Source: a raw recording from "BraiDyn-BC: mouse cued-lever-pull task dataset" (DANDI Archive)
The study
25 mice were imaged over 15 sessions while water-restricted and head-fixed, learning to pull a lever with the right forelimb within 1 s of a tone and hold it for water. The collection was made to relate cortex-wide activity to movement and to behavioural change during learning.

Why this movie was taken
It is one excerpt of many, not chosen for its content. Awake female VGluT1-Cre::Ai162 mouse VG1-GC#87, 112 days old, training day 14 (2 of 374 trials rewarded that session). GCaMP6s in excitatory neurons is imaged across the dorsal cortex through intact skull: population calcium, not single cells. Olfactory bulbs at top, visual cortex at bottom, left hemisphere on left. Left panel: blue-excited fluorescence, fixed contrast. Right panel: blue minus violet dF/F against each pixel's 25th percentile in this clip, -15.9% (black) to +37.0% (white); some blood-flow signal may remain on vessels. 199 frames, 0 to 59.4 s, about 0.3 s apart, each averaging 9 raw frames, so faster changes are blurred. No scale. Tones (0.2 s): 3.9, 8.8, 16.4, 21.3 (pull too short), 25.6, 30.6, 35.5, 40.5, 45.4, 52.1, 57.1 s; the others missed. Lever pulls: 12.4, 21.7, 48.1 s. Water drop: 38.1 s. Licks: 3.1, 21.6-21.8, 22.6 s. Load-sensor body movement is highest at 2-4 and 22-28 s.

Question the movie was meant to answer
Does cortical activity change around tones, pulls, licks, water or body movement, and if so where and when?

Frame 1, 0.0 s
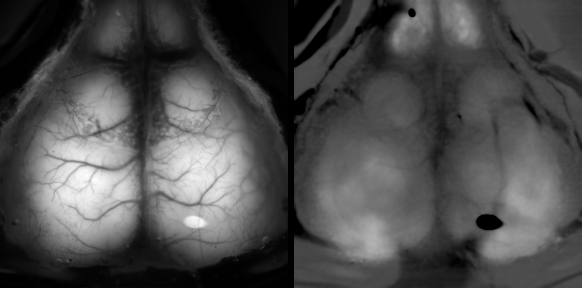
Excitatory neurons across both hemispheres of this awake mouse carry GCaMP6s, so each patch of dorsal cortex reports the summed calcium of many cells and their processes, mostly in the upper layers. From front to back lie the olfactory bulbs, the frontal and motor areas, the somatosensory cortex with retrosplenial cortex along the midline, and the visual cortex. These areas are linked to each other, across the callosum and with the thalamus, so activity usually spreads broadly and often symmetrically. In other mice, movement and arousal drive much of it. The tones, pulls, licks and water drop will test which areas respond here, in an animal that earned only two rewards this session.

No listed event has happened yet, but the cortex is not silent. Both olfactory bulbs and posterior visual areas sit well above their low-activity baseline, as does right lateral cortex, probably including somatosensory areas, while frontal-motor and midline cortex stay nearer baseline. Breathing-linked input may drive the bulbs, and spontaneous activity or arousal the posterior cortex, though one frame cannot establish either. The dark surface veins absorb light, so residual blood-flow signal could shape the pattern near them, and the saturated spot over right posterior cortex gives no neural reading.

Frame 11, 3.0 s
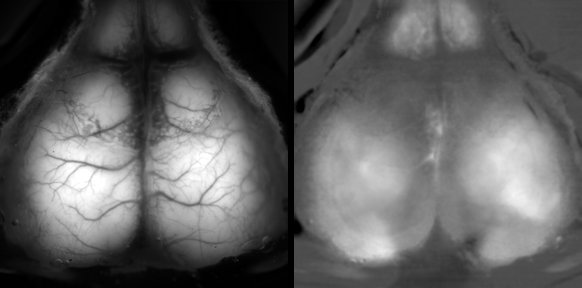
Excitatory populations in somatosensory, parietal and visual cortex become strongly active in both hemispheres as the mouse starts its first bout of body movement. Activity first falls across most of the cortex, reaching a low near 0.9-1.2 s, while paired anterolateral frontal patches, probably motor-related, rise at 0.6 s, dip and rise again by 1.2-1.5 s. Calcium then climbs broadly from 1.8 s. At 2.4 s lateral somatosensory cortex is about twice as strong on the right, and by 3.0 s central and lateral somatosensory areas and visual cortex are strong on both sides, with left visual cortex above right. The frontal patches have meanwhile subsided.

The rise precedes the first tone (3.9 s) and begins before the lick at 3.1 s, so neither can have started it. Touch and proprioceptive feedback from limbs and body, with arousal, is a likely source, though the frontal patches could be preparatory or merely spontaneous. The olfactory bulbs fade by 1.2-1.5 s and recover by 2.1 s, perhaps with changing sniffing. Brightening along midline vessels probably reflects movement or residual blood signal rather than neurons.

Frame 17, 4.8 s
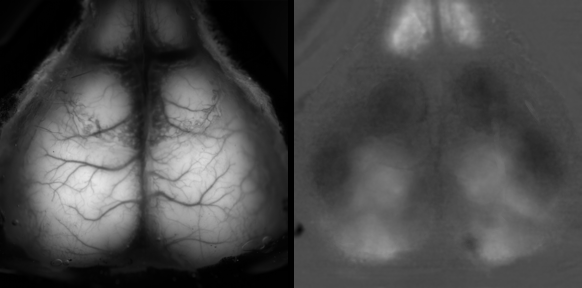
The excitatory populations are leaving their movement-related state. Calcium peaks around 3.3-3.6 s, strongest in a right posterolateral band at about 33% dF/F, then retreats to the central somatosensory-parietal cortex of both hemispheres, probably including limb and trunk areas, plus posterior visual cortex. Frontal-motor patches sink below baseline together by 3.6 s, slightly deeper on the right, and lateral somatosensory cortex, perhaps face-related, follows by 4.5-4.8 s. Frontal cortex never joins this wave.

The 3.9 s tone evokes no visible rise: the decline simply continues and steepens after 4.2 s, and the mouse makes no pull. Auditory cortex lies far lateral and may be poorly seen. The lick at 3.1 s coincides with the peak but cannot be separated from body movement. Fading sensory feedback and arousal probably explain the fall, smoothed by slow GCaMP6s decay; the sub-baseline patches could reflect reduced firing or residual blood-volume signal. The olfactory bulbs stay high, so their drive, perhaps sniffing, is not tied to this cortical decline.

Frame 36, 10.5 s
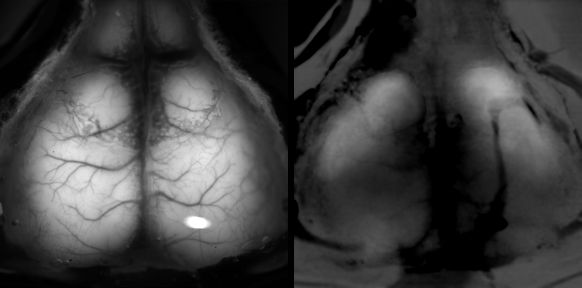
Excitatory populations at the front and back of cortex now take turns being active, almost symmetrically in both hemispheres. At 5.7 s frontal-motor and lateral somatosensory cortex fall far below baseline while visual cortex is high. By 6.6 s the anterior areas recover, and by 7.8 s anterolateral frontal cortex is strongly active while posterior cortex has quietened. Visual cortex leads again at 8.7-9.6 s, then frontal and anterior lateral areas at 10.5 s.

No pull or lick occurs here, and the 7.8 s frontal rise precedes the 8.8 s tone, so this is probably internally generated, perhaps tied to slow arousal changes or unrecorded whisker or face movement. The 10.5 s rise comes 1.7 s after the tone and about 2 s before the pull, but resembles the earlier one, so neither a response nor preparation is established. The bulbs fade before 8.7 s, perhaps with reduced sniffing. Later darkening along midline, vessels and bulbs probably reflects stray light, not lost activity.

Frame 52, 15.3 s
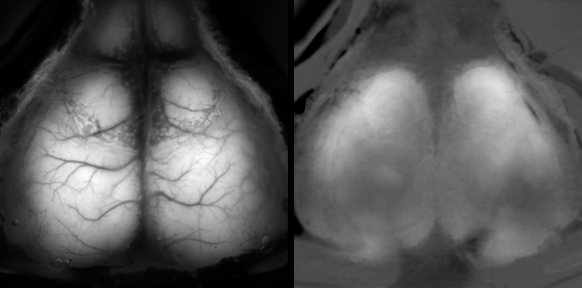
Excitatory activity passes from front to back around the 12.4 s pull, then returns to the front. Frontal-motor and anterior lateral areas strengthen in both hemispheres by 11.4 s. By 12.0 s activity has shifted to lateral, probably whisker, somatosensory cortex, with a small central patch, clearest on the left from 11.7 to 13.2 s. At 12.9 s frontal cortex is quiet while that patch and left visual cortex stay raised; frontal areas lead again at 13.8 s and weaken by 14.4 s.

The somatosensory shift precedes the registered pull, so it could reflect early limb or postural movement. The central patch lies behind and medial to the left area that pulls activate most in this mouse on training day 2, so it is probably hindlimb-trunk rather than right-forelimb cortex. A weaker right counterpart is partly masked by stray light, and similar alternations occurred without pulls, so a pull response is unproven.

At 15.3 s frontal and anterior lateral cortex are strongly active before the next tone, probably another spontaneous or movement-linked rise. Stray light is fading over these frames, raising midline and vessels too, so only the regional pattern, not the global jump, is probably neural.

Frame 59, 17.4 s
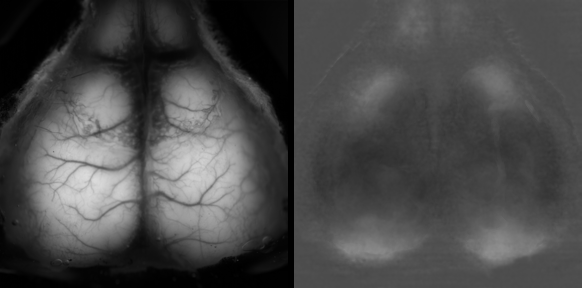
Excitatory activity again passes from front to back in both hemispheres, then most of the cortex quietens. Frontal-motor and anterior lateral areas stay strong to 15.6 s; by 15.9 s calcium is more even, including midline retrosplenial and posterior lateral cortex, and by 16.2 s visual cortex leads. This handover precedes the 16.4 s tone, so the tone cannot have started it; it probably reflects spontaneous or arousal-linked network activity. The last stray light fades by 15.9 s, before the cortical fall.

Between 16.2 and 16.8 s frontal and central areas drop quickly while visual cortex stays high. Somatosensory cortex then sinks below baseline, and paired anterolateral frontal patches re-emerge from 17.1 s. No pull follows, and similar patches arose without a tone, so a response to this one is unproven. The bulbs rise by 16.8 s, perhaps with sniffing.

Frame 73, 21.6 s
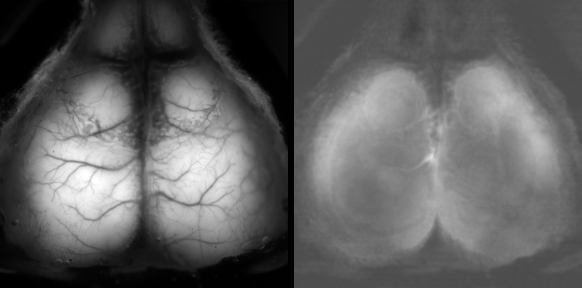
Excitatory populations swing between near-global quiet and regional activity, then recruit most of dorsal cortex as the mouse pulls and licks. At 18.0 s the frontal patches have collapsed and both hemispheres lie below baseline, deepest in frontal-motor and lateral somatosensory areas. By 18.9 s paired posterolateral patches dominate, with weaker frontal and retrosplenial activity. The left patch overlies the territory that right-whisker stimulation drives most in this mouse under anaesthesia, so these are very probably whisker somatosensory cortex. No listed event accompanies them, so unrecorded whisking or internal dynamics are possible sources. They fade by 19.5-20.1 s.

From 20.4 s frontal-motor and anterior lateral cortex climb, and by 21.0 s they are strongly active while visual cortex is far below baseline. This precedes the 21.3 s tone, so the tone did not start it; it could reflect preparation, but resembles earlier rises without pulls. By 21.6 s activity has spread into central, retrosplenial and visual cortex, visual cortex jumping from about -10% to +8% within one frame, while the frontal peak has weakened slightly. Tone, licking, pull onset and another spontaneous front-to-back handover overlap here and cannot be separated. The sharply outlined midline vessels suggest brain movement or residual blood signal, so some of the broad rise may not be neural.

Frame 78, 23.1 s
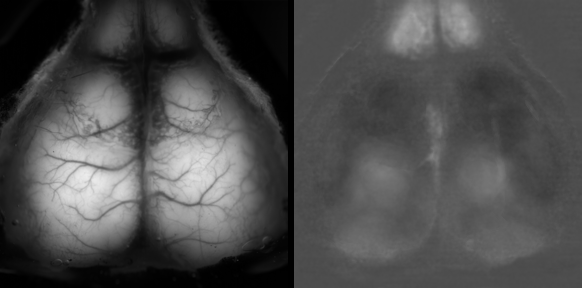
Excitatory activity hands over from the front to central somatosensory-parietal and visual cortex as the mouse pulls (21.7 s) and enters its second bout of body movement. Frontal-motor cortex falls quickly to near baseline by 22.2 s and below it by 22.8-23.1 s, deepest on the right. Meanwhile a focus appears on the left at 21.9-22.2 s, close to the site that pulls activate most in this mouse on training day 2, so probably right-forelimb somatosensory cortex. By 22.5 s the left peak has moved back and toward the midline, into probable hindlimb-trunk cortex, and a right counterpart, visible from 22.2 s, matches it; both weaken by 23.1 s alongside visual cortex.

The bilateral stage repeats the 3-5 s movement pattern, which strengthens the case for limb and body feedback plus arousal. The brief left focus fits feedback from the pulling forelimb, but it differs in place from the left patch near the 12.4 s pull, and one such case cannot prove a pull response. The lick at 22.6 s follows the rise, so it did not start it.

The olfactory bulbs climb steadily while frontal cortex falls, probably with increased sniffing. Midline vessels stay outlined, so signal there remains unreliable.

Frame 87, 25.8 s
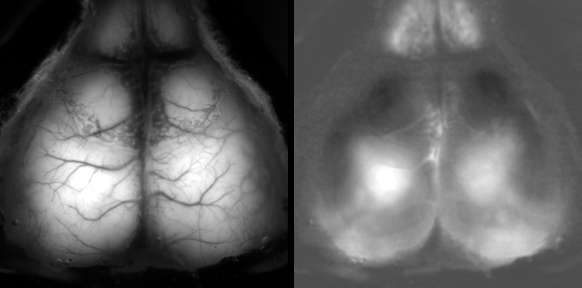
Excitatory populations in limb-trunk and parietal cortex are recruited a second time within the same movement bout, and more strongly. The first wave ebbs until about 23.7 s. Calcium then recovers in both central patches and visual cortex by 24.0 s and jumps by 24.6 s. The left patch keeps growing around a compact core, while the right one extends anterolaterally, into the probable left-forelimb area, until 25.2 s, then becomes rounder. Anterolateral frontal cortex stays below baseline throughout, so this wave has no frontal lead.

No pull or lick falls in this interval, so continued body movement, through sensory feedback and arousal, is the likeliest driver. The left core lies in probable hindlimb-trunk cortex, behind the brief left focus seen just after the pull, so it says little about lever pulling and suggests hindlimb or trunk movement. The 25.6 s tone comes after the rise and recruits no new area by 25.8 s. The bulbs remain high, perhaps with sustained sniffing. Sharpening midline vessels probably reflect brain movement or blood signal.

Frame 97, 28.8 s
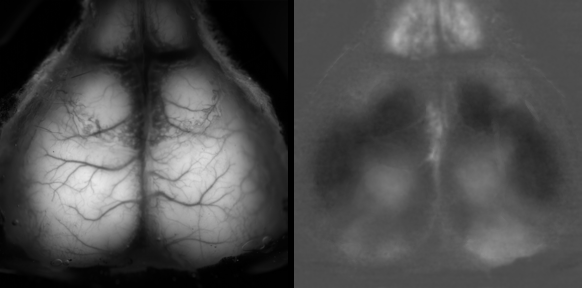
Excitatory populations in limb-trunk and parietal cortex stay strongly active while the movement bout lasts, then quieten as it ends. The left core is largest around 26.1-26.4 s, above the 37% dF/F limit of the display. The right one matches it by 27.0 s, with activity extending into the probable left-forelimb area to 27.9 s, when the right side is slightly the stronger. This shift in balance suggests changing input from the two sides of the body, perhaps as different limbs move.

Both patches begin to weaken by 28.2 s and nearly disappear by 28.8 s, close to the end of high body movement, as expected if sensory feedback and arousal sustained them. By 28.8 s lateral somatosensory and posterior frontal-motor cortex sink below baseline, as after the first bout, while the outer frontal rim briefly recovers; reduced firing or residual blood-volume signal could explain the fall. Visual cortex fades too, less on the right, while the bulbs stay high.

The 25.6 s tone brings no frontal rise and no pull. The midline flare at 26.7-27.0 s follows vessels, so it is not clearly neural.

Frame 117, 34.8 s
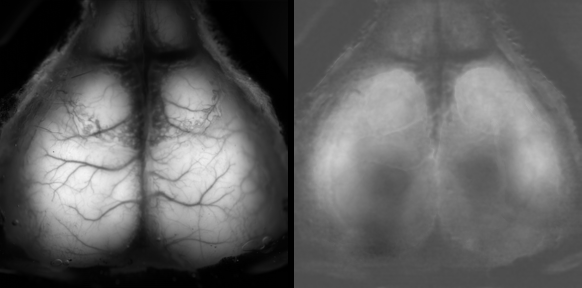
Excitatory populations leave the movement pattern for several mostly quiet seconds, then switch to nearly its opposite. At 29.1-29.4 s most of cortex lies below baseline, deepest laterally; by 29.7 s anterolateral frontal cortex has recovered. It rises again at 30.6 s, in the frame that contains the tone, and by 30.9 s calcium is weakly raised over most of cortex. It subsides by 31.8 s without a pull, but similar frontal rises occur without tones, so a tone response is unproven. At 32.7 s somatosensory and visual cortex are below baseline. Medial frontal, lateral somatosensory and retrosplenial areas flare weakly at 33.3 s, and by 33.9 s only frontal cortex stays raised.

By 34.8 s frontal-motor and lateral somatosensory cortex are strongly active in both hemispheres, while the limb-trunk areas and left visual cortex stay low. This precedes the 35.5 s tone, with no listed pull or lick, so it is probably spontaneous or linked to unrecorded face or whisker movement, as in earlier frontal rises. Outlined vessels suggest some brain movement or blood signal.

The olfactory bulbs fade over these seconds, perhaps as sniffing slows after the bout.

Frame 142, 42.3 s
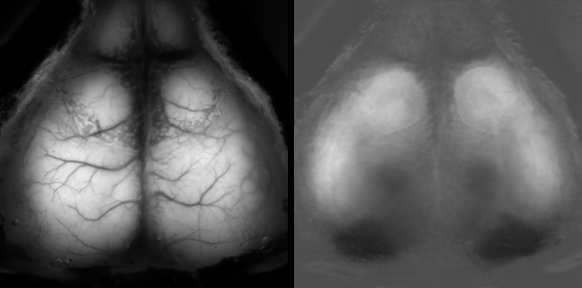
Excitatory populations alternate between two opposed, nearly symmetrical states. In one, frontal-motor and lateral, probably face and whisker, somatosensory cortex are active together; in the other, limb-trunk and visual areas lead. At 36.0 s, just after the 35.5 s tone, activity has spread from the first state across most of dorsal cortex. It subsides, and the frontal-lateral pattern returns at 37.5-37.8 s. After the 40.5 s tone, visual cortex jumps from about -9% to +6% at 40.8 s with retrosplenial cortex, then cortex is nearly flat at 41.1 s. Both tones are thus followed by a posterior rise and a frontal-lateral fall, a small step in one case and a large one in the other, but such handovers also occur without tones.

By 38.1 s limb-trunk cortex, stronger on the left, and visual cortex rise while frontal cortex is falling. The limb-trunk rise begins at 37.8 s, before the 38.1 s water drop, so water did not start it, though it could add. From 39.0 to 40.2 s the frontal-lateral state is strong and posterior cortex increasingly suppressed; it returns by 41.4 s and persists at 42.3 s. Orofacial movement might contribute, but no lick is recorded and similar rises preceded the water, so a reward response is unproven.

The olfactory bulbs are raised at 36.0-38.4 s and low at 39.9 and 42.3 s, perhaps because sniffing changes between these states.

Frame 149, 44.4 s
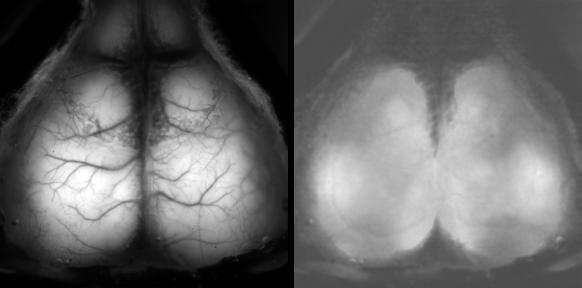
Excitatory populations break out of the frontal-lateral state and recruit almost all of dorsal cortex, with no tone, pull, lick or water listed. The state weakens at 42.6 s, and by 42.9 s posterolateral patches, probably whisker somatosensory cortex, stand out while limb-trunk and visual areas stay suppressed. Calcium then rises quickly from 43.2 s along midline retrosplenial cortex and into the central areas, with lateral visual cortex recovering more slowly. The rise stops at the cortical edges and spares the tissue over the venous sinuses, so stray light is an unlikely cause.

A compact right central patch, probably limb-trunk cortex, stands out at 43.8-44.1 s without a left counterpart, perhaps reflecting a small left-sided body movement. Both whisker patches fade by 43.8 s, then return strongly by 44.4 s as anterolateral frontal cortex weakens. This resembles 18.9 s but on a much higher background, so whisking with rising arousal is plausible, though neither was measured here. The bulbs stay low, so the recruitment does not extend to them.

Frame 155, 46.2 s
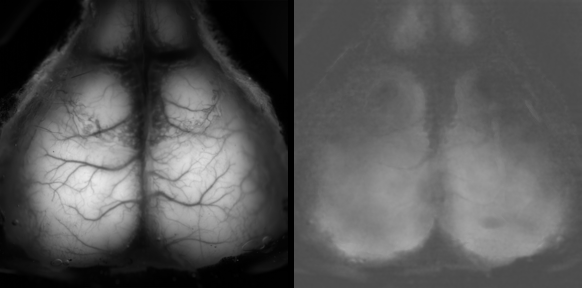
Excitatory activity completes another front-to-back handover, then subsides across cortex. From 44.7 s the anterolateral frontal areas fall quickly and the whisker patches dissolve into a broad posterior field. By 45.3 s frontal-motor and lateral somatosensory cortex are at or below baseline in both hemispheres, deepest on the right, along an oblique border with strongly active limb-trunk, parietal and visual areas. A medial frontal strip stays raised. Visual cortex steps up further by 45.6 s, from about 20% to 29%, then activity drops sharply by 45.9 s, leaving a weak posterior residue at 46.2 s, with retrosplenial cortex lower than its neighbours.

The handover precedes the 45.4 s tone, so the tone did not start it. The visual step comes just after the tone and resembles the one at 40.8 s, so sound or a small movement triggered by it could contribute; the collapse follows too, but similar collapses occurred without tones. No pull follows by 46.2 s. The pattern resembles the two movement bouts although recorded movement peaked elsewhere, so smaller movements or internal dynamics may also produce it.

The bulbs rise from 45.6 s as cortex falls, perhaps with renewed sniffing; this opposite change argues against uniform dimming.

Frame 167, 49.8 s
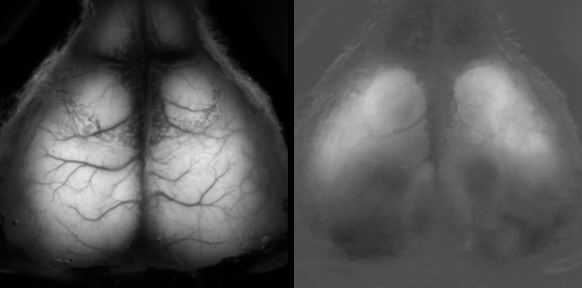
Excitatory populations flip from a posterior to a frontal-lateral state, and the pull at 48.1 s falls in the weak phase between them. At 46.8 s the paired posterolateral patches, probably whisker cortex, re-emerge with raised medial and visual cortex. By 47.4 s activity has collapsed, leaving frontal-motor and lateral somatosensory areas below baseline. The whisker patches flare again at 47.7 s, 0.4 s before the pull, and subside by 48.0 s; whisking or early movement is possible but was not measured. At 48.3 s a weak posterior rise follows, and by 48.6 s cortex is nearly flat, with no distinct limb-trunk patch on either side.

This weakens any link between limb-trunk activity and pulling. In probable forelimb cortex calcium reaches only about 4% on the left and 2% on the right at 48.3 s, far less than on the left after the 21.7 s pull, which came with body movement. By 49.2 s frontal-motor and lateral somatosensory cortex are strongly active in both hemispheres, and by 49.8 s limb-trunk and visual areas sink further. The rise follows the pull, so delayed movement or outcome-related activity is possible, but similar states arose without pulls.

The bulbs fade as the frontal state begins, as at 39.9 s, perhaps with reduced sniffing.

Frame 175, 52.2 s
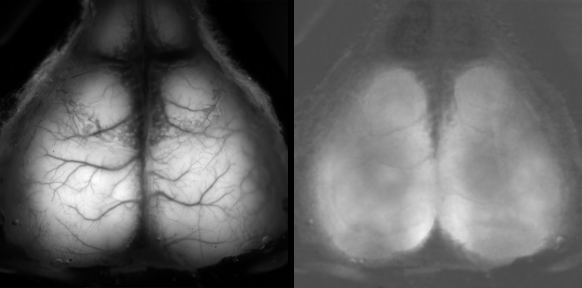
Excitatory populations hold the frontal-lateral state until about 51.3 s, then recruit most of dorsal cortex, led by midline retrosplenial cortex. The state is not rigid. At 50.1 s medial and visual areas rise briefly, leaving paired limb-trunk areas as round low islands, but by 51.0 s posterior cortex has fallen back while frontal-motor and lateral somatosensory cortex stay strong.

By 51.9 s frontal activity has weakened and calcium is climbing along the midline, while lateral visual cortex still lags. By 52.2 s posterior retrosplenial cortex is strongest and visual cortex has joined. This repeats the order seen from 43.2 s, so it may be a recurring network transition, perhaps driven by arousal. The rise precedes the 52.1 s tone, so the tone did not start it, though it could add to the last step.

Limb-trunk cortex stays relatively low, apart from a small left core, unlike in the movement bouts. The bulbs stay low, so they do not share this recruitment.

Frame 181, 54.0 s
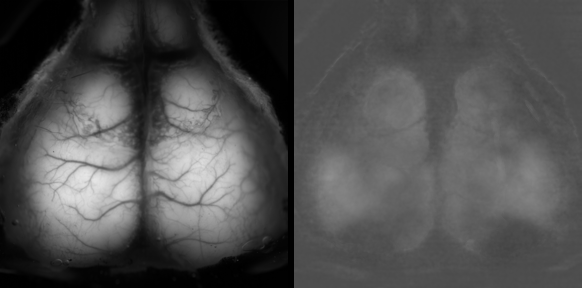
Excitatory populations finish the broad recruitment and collapse, and activity then passes from limb-trunk to probable whisker somatosensory cortex. At 52.5 s calcium is high and nearly even across dorsal cortex, with the low limb-trunk islands filled in. By 52.8 s most of it has dropped sharply, leaving the small left core and weak posterior activity. This follows the 52.1 s tone, but similar collapses occurred without tones, and no pull follows.

At 53.4 s paired limb-trunk patches appear, larger and stronger on the right, with a modest frontal rise. They fade by 53.7 s as lateral somatosensory areas strengthen, and by 54.0 s paired posterolateral patches dominate while lateral visual cortex falls to or below baseline, clearest on the right. A small body movement followed by whisking could explain this sequence, as could activity spreading between neighbouring somatosensory areas. The patches recall 18.9 s, again with no listed event.

The bulbs recover slightly from 53.1 s, perhaps with sniffing.

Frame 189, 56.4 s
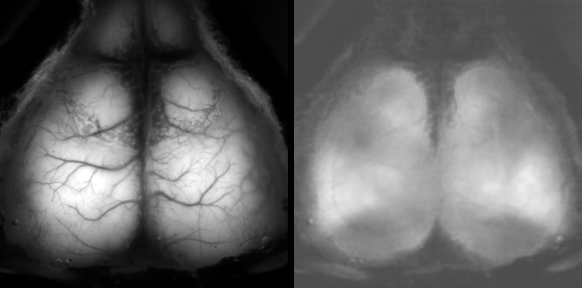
Excitatory populations in probable whisker somatosensory cortex become active again, now together with medial frontal cortex. The first posterolateral patches persist at 54.3 s as a compact left limb-trunk core flares, then fade by 54.6 s while the core still glows. By 54.9 s activity is low, with anterior lateral and lateral visual areas below baseline. Both whisker patches then return by 55.2 s alongside paired medial frontal patches and raised midline cortex, and strengthen by 55.5 s. After easing to 56.1 s, calcium rises further by 56.4 s, spreading into anterolateral frontal and limb-trunk/parietal areas, including a small right focus, while lateral visual cortex lags.

In other mice, whisker somatosensory cortex sends strong projections to primary and secondary motor areas (PMC11469677), so this pairing strengthens the case for whisking, with arousal probably adding the broad rise; whisking was not measured. No tone, pull, lick or water falls here, and the next tone comes at 57.1 s. The bulbs dim by 54.9 s and stay low, so they do not share the recruitment.

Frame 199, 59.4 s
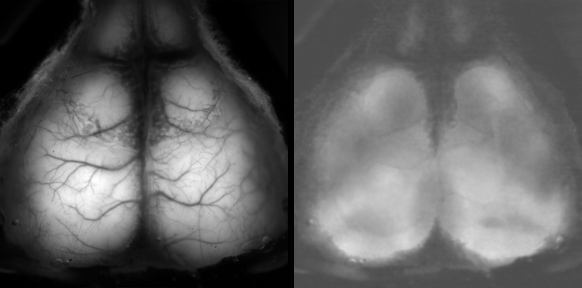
Excitatory populations in probable whisker somatosensory cortex dip and surge once more, then hand over to posterior cortex. Activity falls broadly by 57.0 s, before the 57.1 s tone, with lateral visual cortex lowest, near baseline. Recovery is visible by 57.3 s: visual cortex steps from about 4% to 13%, and both lateral somatosensory patches strengthen to 58.5 s, now farther from the midline and most compact on the right. The tone could have contributed, but similar patches preceded it and no pull follows, so renewed whisking is at least as plausible.

By 58.8 s anterior lateral cortex drops steeply; by 59.4 s limb-trunk/parietal and visual areas lead behind an oblique border, as at 45.3 s, with retrosplenial cortex lower. A band within visual cortex stays low, and anterolateral frontal patches are re-emerging. The bulbs stay just above baseline.

Across the clip, body movement has the clearest link, with bilateral limb-trunk/parietal and visual activity and raised bulbs in both bouts. Visual cortex also stepped up just after six of the eleven tones, more often than chance timing predicts, though usually amid a state change. Pulls, licks and the single water drop show no separable, consistent response amid the ongoing alternation.

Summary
Excitatory populations across the dorsal cortex moved between recurring, nearly symmetrical states. In one, frontal-motor and lateral somatosensory cortex were active together (7.8, 34.8, 39.9, 49.8 s). In the other, limb-trunk/parietal and visual areas led while the front fell (3.3-4.8, 22.5-28.2, 45.3 s). Activity often passed from the frontal to the posterior state within about a second (15.6-16.2, 21.0-22.5, 44.4-45.3 s), with quiet or weak phases between (18.0, 29.1-33.9, 48.6 s). Near-global recruitments rose along the midline from 43.2 and 51.9 s. Paired posterolateral patches flared at 18.9, 47.7, 54.0 and 55.5-58.5 s; the left one overlies the territory that right-whisker stimulation drives most in this mouse under anaesthesia, so they are very probably whisker cortex. The olfactory bulbs were highest in the movement bouts.

Such states probably arise from callosal, cortico-cortical and thalamic connections, shaped by arousal and sensory feedback from movement, none of which was separated here. Slow GCaMP6s decay and averaging blur the order of events, stray light (0-4.5 and 8.4-15.9 s) and residual blood signal limit weak or midline changes, and "below baseline" means only below each pixel's 25th percentile in this clip.

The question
Partly. Body movement has the clearest link: limb-trunk/parietal and visual cortex rose on both sides in both bouts (2.1-4.8 and 22.2-28.2 s), while frontal cortex fell, and the patches faded as the second bout ended (28.8 s). In 2 s averages outside the main stray-light period, movement correlated with the bulbs (r about 0.7-0.8), limb-trunk cortex (0.6-0.7) and, inversely, anterolateral frontal cortex (about -0.6). Two bouts drive most of this, and a similar state appeared at 45.3 s without high recorded movement.

Tones brought no consistent frontal or pull-related response. Visual cortex, however, stepped up by 4-17 percentage points just after six of eleven tones (21.3, 35.5, 40.5, 45.4, 52.1, 57.1 s), where chance timing predicts about two. This is suggestive, not established: it was noticed afterwards, the 21.3 s case overlaps a pull and licks, most cases fell in a state change, and four missed tones in this mouse on training day 2 showed no clear step. In other mice, sounds evoke visual-cortex activity that small sound-triggered body movements predict (PMC9905016), so hearing and movement cannot be separated here.

The three pulls differed: a central hindlimb-trunk-like patch near 12.4 s; a brief left forelimb-area focus after 21.7 s, then bilateral patches overlapping licks and movement; and nearly flat cortex after 48.1 s. Licks coincided with movement. The limb-trunk rise around the single water drop (38.1 s) began before it, so reward is inconclusive.

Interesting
1. The bulbs were often high when frontal cortex was low (22.8-28.8 s) and low in the frontal-lateral state (39.9, 42.3, 49.8 s; r about -0.5 overall), though both rose at 36.0 s. Sniffing may change with movement and cortical state. Confidence is moderate for the pattern and low for the cause. A nasal-flow sensor, plus correlation across sessions, would test it.

2. Limb-area activity changed side and place: a left forelimb-like focus just after the 21.7 s pull, a left-dominant hindlimb-trunk-like core at 25.8 s, matched on the right by 27.0 s with a forelimb-like extension, right alone at 43.8 s, and a left core at 51.9-52.8 s. This may report which limb moves. Confidence is moderate for the asymmetry and low for the meaning. Tracking each paw on video and mapping areas by limb stimulation would test it.

3. Frontal-motor and lateral somatosensory cortex sank below baseline in and after movement (4.8-5.7, 23.7, 29.1 s). This could be active suppression, reduced whisker or face input, or blood-volume change; in other mice orofacial cortex firing does fall transiently while licking is withheld (PMC8285666). Confidence is high that the signal fell and low that firing did. Examining the violet channel and recording spikes there would separate these.

